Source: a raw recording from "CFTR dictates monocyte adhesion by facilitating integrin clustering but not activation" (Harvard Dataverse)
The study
The authors ask what role the chloride channel CFTR, mutated in cystic fibrosis, plays in monocyte adhesion and in the integrins that support it. Flow-chamber movies were recorded on three experiment days, with or without the chemokine CCL2 and with 0, 10 or 50 µM CFTR inhibitor.

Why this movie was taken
It is one of many short fields collected to compare adhesion between conditions, not chosen for what it shows. Here monocytes (source not recorded for this assay) were treated with 50 µM CFTR inhibitor (compound and timing not recorded), with CCL2; no addition during the movie is recorded. The paper describes a chamber coated with P-selectin and ICAM-1. Single-panel transmitted light with DIC-like relief, no fluorescence; integrins are not labelled. Dark bands at top or bottom appear to be channel walls. Flow is inferred to run right to left; shear stress and time since perfusion began are unknown. 30 raw frames, 0.1 s apart (inferred), 0 to 2.9 s; 512 x 512 px, about 0.97 µm per pixel (inferred). Fixed contrast, no registration. 'Adherence' names the assay, not each cell's behaviour. Cell density varies between fields.

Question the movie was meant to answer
Which monocytes stay in place and which move over these 3 s, with CCL2 and CFTR inhibitor present?

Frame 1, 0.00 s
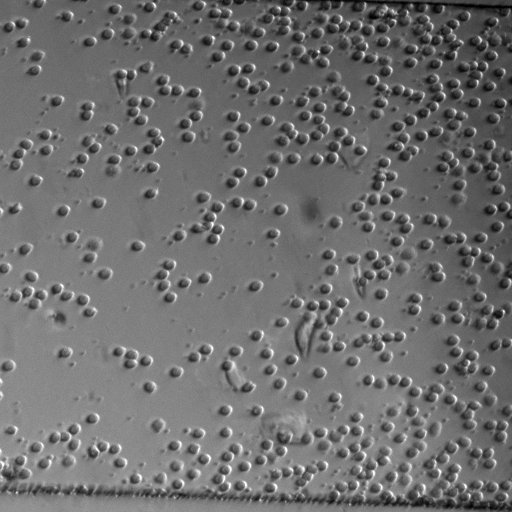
Monocytes are being tested here on a stripped-down vessel wall, a flow chamber described as coated with P-selectin and ICAM-1. In work on leukocyte recruitment, PSGL-1 on the monocyte forms short-lived bonds with P-selectin, so the cell tethers and rolls. CCL2 signalling through CCR2 then switches β2 integrins such as LFA-1 to a high-affinity state, and their bonds to ICAM-1 can hold the cell against shear. The experiment asks whether CFTR influences this step. These cells have CCL2 but also 50 µM CFTR inhibitor, so the test is whether they stay put or are carried along.

At this moment several hundred monocytes occupy the field, most sharply outlined in one plane, which suggests they lie at or near the coated floor. A few blurred ones probably sit above it, perhaps still in the stream. Nearly all are round, with no obvious spreading or polarised front, so any attachment has not yet progressed to crawling. They are denser toward the inferred upstream side and along the channel walls, where slower flow may favour settling, and many sit in short chains or clusters, possibly because captured cells help catch others. A still frame cannot separate arrested from rolling or merely settled cells; displacement in later frames must do that.

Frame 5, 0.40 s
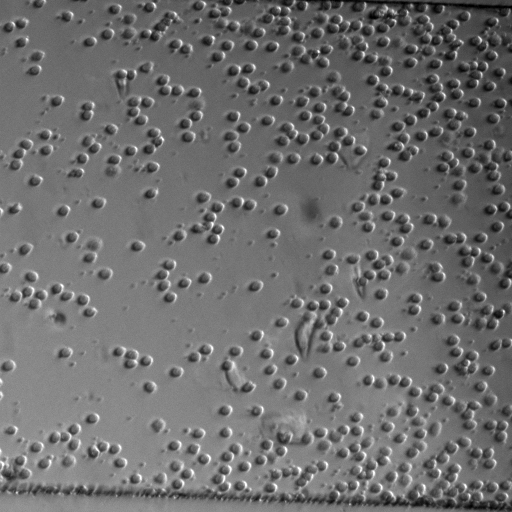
Nearly all the monocytes hold their places over these 0.4 s. Chains, clusters and isolated cells keep their spacing, so with CCL2 present, 50 µM CFTR inhibitor has not left this population drifting freely. LFA-1 bound to ICAM-1 could be holding them, but a P-selectin pause can last this long, and settled cells would also look still if flow were weak.

A few cells do move. Near the lower channel wall, two monocytes advance in the inferred flow direction while their neighbours stay put. The one further downstream covers about half a cell diameter, roughly 15 µm/s, and closes on a pair of stationary cells; the other covers about 3 µm and comes up against the cell ahead. A couple of cells on the inferred downstream side near the upper wall creep one or two micrometres the same way. Such slow, selective motion suits rolling on short-lived PSGL-1 bonds, though unbound cells sliding in slow near-wall fluid remain possible.

The blurred cells I thought might be in the stream mostly stay still too, so they are probably attached or resting at another depth.

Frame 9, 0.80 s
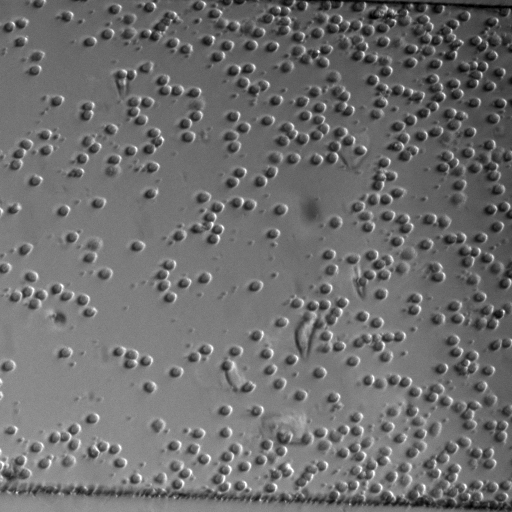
A monocyte lets go and shows what the flow does to a cell that is no longer held. Beside the upper wall it had shifted only a few micrometres by 0.6 s; it then leaves its place and becomes a faint streak running downstream, at about 1.4 mm/s. A second faint streak, probably a cell already free in the stream, crosses the middle of the channel between 0.6 and 0.7 s at about 2.5 mm/s or more. So the channel is being perfused in the inferred direction, and the monocytes that keep the same neighbours and spacing are resisting real drag. Settling in still fluid cannot explain them. LFA-1–ICAM-1 arrest, a longer P-selectin hold or nonspecific sticking still could.

Near the lower wall, the mover further upstream covers about 12 µm, half of it between 0.6 and 0.7 s, and passes over or around the cell ahead, which is not pushed away. The other lower-wall mover slows to about 2 µm as it meets its two stationary neighbours. Near the upper wall, another monocyte creeps about 3 µm while the cell beside it stays, opening the gap between them. All of these travel tens of times slower than the released cell, so something restrains them, most simply turnover of PSGL-1 bonds. How the CFTR inhibitor affects this balance needs the comparison fields.

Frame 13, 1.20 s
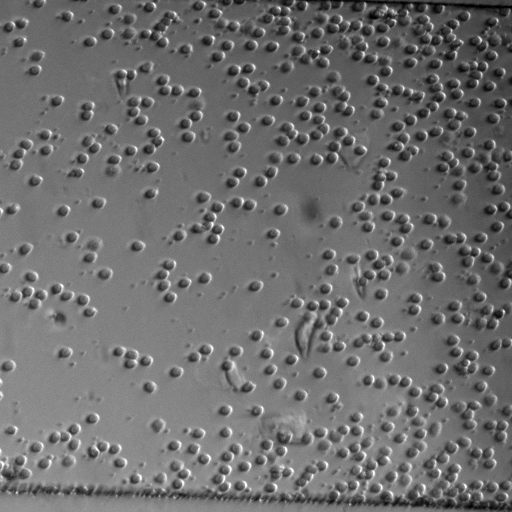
Most monocytes stay held through 1.2 s while a small minority rolls or slides past them, so the population remains mixed under CCL2 and CFTR inhibitor. The mover near the upper wall covers about 10 µm against 3 µm in the previous interval, nearly all of it between 0.9 and 1.1 s, when its outline goes soft, and comes up beside a cluster whose cells stay put. That sudden step fits a cell whose last loaded PSGL-1 bonds failed and which was then caught again, because a fully free cell would have left at more than 1 mm/s.

Near the lower wall, the overlapping pair separates: one outline is clear again, and the mover has passed over or around it and, about 6 µm further on, overlaps another cell downstream. The passed neighbour stays close to its place, as a firmly held cell would.

On the upstream side, above the crowded lower region, another monocyte advances about 4 µm and closes up to a stationary pair. Such contacts could lengthen chains, but whether the movers stop there, by cell–cell contact or integrin arrest, is not yet visible.

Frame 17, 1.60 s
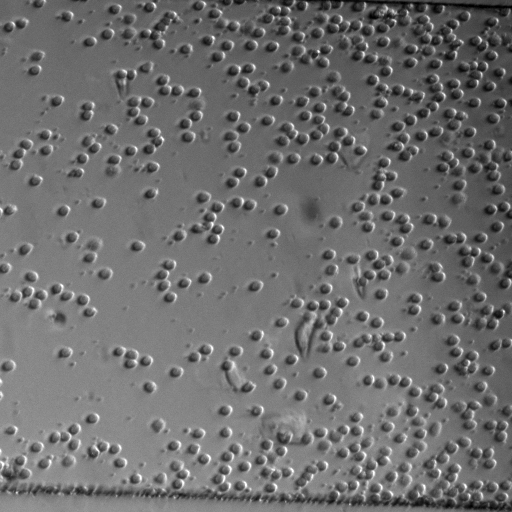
Another monocyte is lost from the surface in these 0.4 s. On the downstream side near the upper wall, a cell that had crept only a few micrometres since the start moves about 1, then 4, then 9 µm in successive tenths of a second and is carried out of view by 1.6 s, leaving only a faint trace. The accelerating loss suits a cell whose few bonds fail one after another, each break loading the rest. Nearly every other monocyte is still held against the flow.

The monocyte near the lower wall covers about 10 µm and has now passed a second neighbour. It was overlapping that cell at 1.2 s and now lies on its downstream side, while the passed cell sits close to its old place. Passing two stationary cells without stopping shows that contact alone does not capture a mover.

The mover near the upper wall slows beside its cluster, covering about 4 µm after 10 µm in the previous interval. New PSGL-1 bonds, contact with the cluster or the start of integrin braking could each do this, but it has not arrested. An isolated monocyte above the crowded lower region creeps about 3 µm downstream in gradual steps, and another at the downstream edge about 2 µm. Such slow creep among stationary neighbours suggests bond-limited motion, but without labels the bonds involved cannot be identified.

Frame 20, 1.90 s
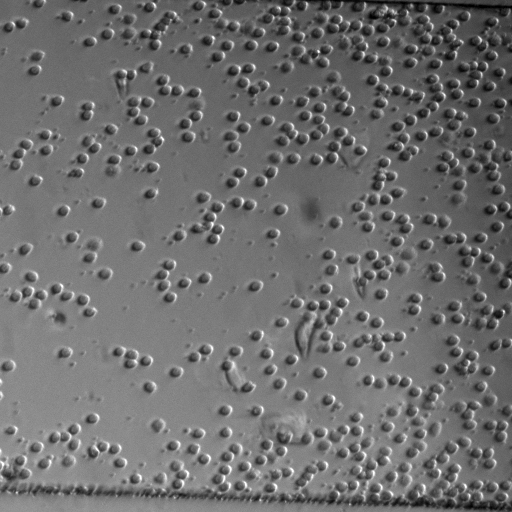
Two partly held monocytes give way between 1.8 and 1.9 s, each stepping about 10 µm downstream within a tenth of a second while their neighbours stay. One is the lower-wall mover, which had come clear of the second cell it passed; its outline fades as it goes and is distinct again afterwards. The other is the upstream cell that had come to rest against a stationary pair, above the crowded lower region; it loses its crisp outline and leaves the pair, so that contact had not produced arrest. Motion within the exposure would soften the outlines, and the cells may also have lifted slightly. Neither is swept away as a free cell would be, so each was probably caught again by new bonds or kept some tether.

The monocyte near the upper wall picks up a little, moving about 4 µm in 0.3 s after 4 µm in the previous 0.4 s, while the cluster beside it stays put. Its earlier slowing was therefore a temporary brake, not integrin arrest. The cell at the downstream edge creeps 1–2 µm further, as if still bond-limited. Nearly all the others still hold their places with CCL2 and the CFTR inhibitor present.

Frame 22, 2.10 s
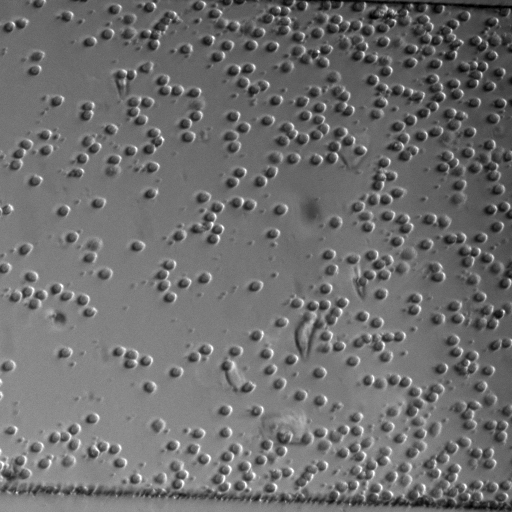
The isolated monocyte just above the crowded lower region, the one creeping at 1.6 s, makes a sudden step downstream, moving about 8 µm in 0.2 s while its neighbours stay fixed. It shifts about 2 µm in the first 0.1 s, when its outline goes soft, then about 6 µm in the next, and is sharp again at 2.1 s. This pause-and-step motion suits a cell whose last load-bearing bonds, perhaps PSGL-1 to P-selectin, gave way, letting it slide or lift slightly before regaining contact. The softness could also be motion within the exposure, and whether the cell is held again is not yet visible. Its gradual creep was a weak hold rather than progress toward integrin arrest.

The upstream cell that left its pair travels another 9 µm or so, still soft in outline, and comes up against stationary cells of the next small cluster. By contrast, the lower-wall mover slows to about 3 µm in 0.2 s as it reaches the gap between two stationary cells. The cell at the downstream edge creeps slightly. Nearly all the others hold their places, so the stationary majority persists with CCL2 and inhibitor present.

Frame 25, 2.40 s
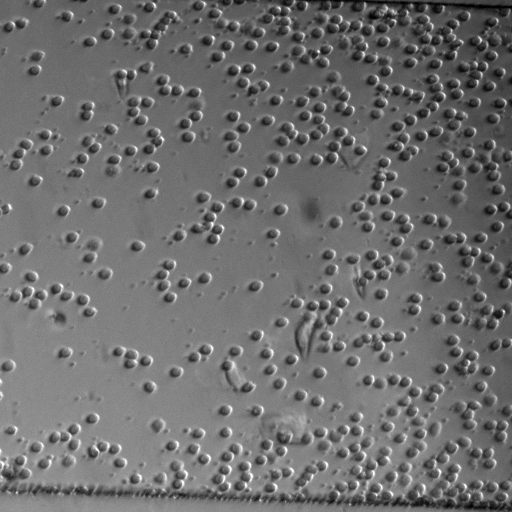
The upstream monocyte that left its stationary pair at 1.9 s steps again, now past the next small cluster above the crowded lower region. It slows to about 2 µm in 0.1 s at 2.2 s, overlapping a stationary cell, then turns soft at 2.3 s and is crisp at 2.4 s about 12 µm further on, on the cluster's downstream side. The cells it passes hold their places. It had therefore been slowed, but not captured, by contact with them; probably its few load-bearing bonds, PSGL-1 or weak integrin, failed together and new ones caught it.

By contrast, the isolated monocyte above the crowded region creeps about 3 µm in small steps after its jump, and the downstream-edge cell creeps 1–2 µm, as expected if bonds release and re-form one by one. Near the lower wall, the cell that passed two neighbours moves only about 3 µm as it settles between two others.

Nearly all the others stay put, so release is rare over 0.3 s. The inhibitor's contribution still needs the comparison fields.

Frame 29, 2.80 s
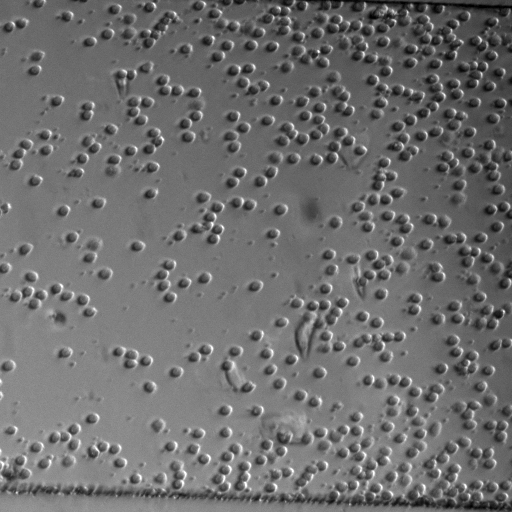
The stationary majority persists to 2.8 s while flow continues. From 2.7 s a faint streak, probably a cell free in the stream, enters from upstream near the upper wall and runs at about 1.8 mm/s through a lane crowded with attached cells without being caught, so neither the coating nor the attached cells capture every passing cell.

The upstream cell that stepped past the small cluster makes one more move. It advances about 4 µm by 2.5 s and 6 µm more by 2.6 s, then barely moves for 0.2 s, about 12 µm from where it was at 2.4 s. It comes to rest beside a softer-outlined cell that has not been pushed away. New PSGL-1 bonds, support from that neighbour or early LFA-1 binding to ICAM-1 could have stopped it; 0.2 s is too short to call it integrin arrest.

The isolated creeper advances another 2 µm. The upper-wall mover, now touching the end of its cluster, creeps about 3 µm while the cells beside it hold, so joining a cluster does not guarantee firm attachment. Near the lower wall, the cell lodged between two others moves only about 2 µm. Motion remains rare and cell-specific with CCL2 and inhibitor present.

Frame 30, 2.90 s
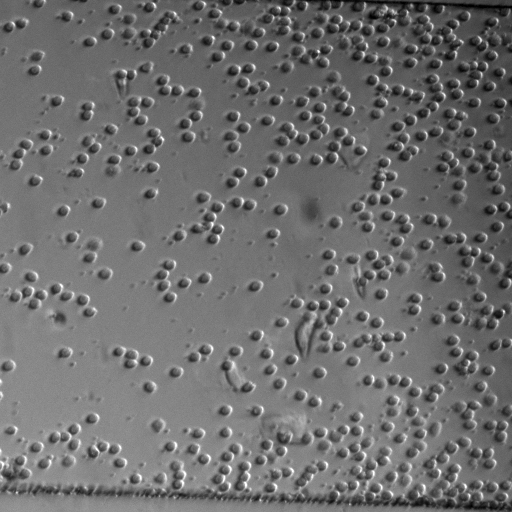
The attached monocytes show no clear new release or step in this last 0.1 s, although the free body near the upper wall runs on downstream at about 1.6 mm/s and passes them without being captured. Chains, clusters and isolated cells keep their spacing, and the cell that stepped past the upstream cluster shows no obvious further advance. At the roughly 15 µm/s seen earlier, a mover would cover only 1–2 µm in this time, so slow rolling could go unnoticed and the pause is not proof of arrest.

Over the whole movie, with CCL2 and 50 µM inhibitor, about 98% of the monocytes stay within a micrometre of their places for about 3 s, about eight creep, roll or step downstream, and two are carried away. Because released cells leave at over 1 mm/s, the majority is held against real flow, not resting in slow fluid. Durable LFA-1–ICAM-1 bonds could hold them, while short-lived PSGL-1 bonds would suit the movers. However, most tiny particles between the cells also stay put, so stillness alone does not demonstrate integrin adhesion; nonspecific sticking remains possible. Nearly all the cells are still round, with no visible spreading. Whether CFTR inhibition made release more common needs the matched fields without inhibitor.

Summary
In leukocyte recruitment generally, PSGL-1 bonds to P-selectin slow a monocyte, and chemokine-activated β2 integrins then hold it on ICAM-1 (PMC13685610). Here, with CCL2 and 50 µM CFTR inhibitor, about 98% of some 390 sharply outlined monocytes stay within a micrometre of their places from 0 to 2.9 s. They do so against real flow: a cell released near the upper wall at 0.6 s is swept downstream at about 1.4 mm/s, and two faint bodies, probably free cells, cross at roughly 1.6–2.5 mm/s. A second cell is lost over the downstream edge by 1.6 s. About eight others stay on the surface but creep or step downstream, tens of times slower than free cells, so bonds or contacts must restrain them. One near the lower wall covers about 50 µm, passing two stationary neighbours by 1.6 s, and barely moves after 2.4 s, lodged between two others. One from upstream covers about 55 µm in steps past two small groups. Uneven travel among stationary neighbours suggests differences in bond number or lifetime. Nearly all cells remain round; integrin activation is not visible, and shear stress is not calibrated.

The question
The movie answers this well for position, not for mechanism. Most monocytes, in chains, clusters and alone, stay in place throughout. The movers are the lower-wall cell (0–2.4 s), a second lower-wall cell (about 14 µm, mostly before 0.4 s, ending between two neighbours), the upper-wall cell (almost 30 µm, throughout), the upstream cell (about 55 µm, mainly 1.8–2.6 s), the isolated cell above the crowded lower region (about 20 µm, with a jump at 2.0–2.1 s), the downstream-edge cell (about 10 µm), a slow creeper above the second lower-wall cell (about 4 µm) and a cell against the lower wall that hops at 1.2–1.4 s. Two cells near the upper wall leave altogether, at 0.6–0.7 s and 1.4–1.6 s. In one same-day field without CCL2 or inhibitor about half the cells shifted over 3 s, so holding still is not simply the default on this coating. In two CCL2 fields without inhibitor 8–10% shifted, and in another 50 µM field about 6%. These few fields give no sign that the inhibitor makes attached cells move more, but densities differ, and cells that failed to attach earlier are not seen, so they do not settle its effect. Staying for 3 s does not prove integrin arrest.

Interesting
1. Two lower-wall movers each end lodged between two stationary cells, one of them after passing two others without stopping. Contact on both sides, local sheltering from flow or new bonds could have stopped them. I am fairly sure of the stops; the first mover's identity is less certain through its overlaps. Longer tracking, comparing stops between cells with stops on open substrate, and ICAM-1 or integrin blockade would test this.

2. Some cells pause, soften in outline and jump about 6–10 µm within 0.1 s. A free cell would go more than 100 µm in that time, so these are brief slips that are caught again, probably as the last loaded bonds break and new ones form. The jumps are clear; lifting is a guess, since motion blur could soften outlines. Faster imaging with height-sensitive contrast, with and without P-selectin blockade, would test it.

3. Several monocytes sit against stationary elongated or flat bodies, perhaps spread cells, residue or coating defects. These could trap cells without specific adhesion. The association is visible, but its cause is uncertain. Imaging the empty coated chamber, then staining nuclei and membranes, would identify them.

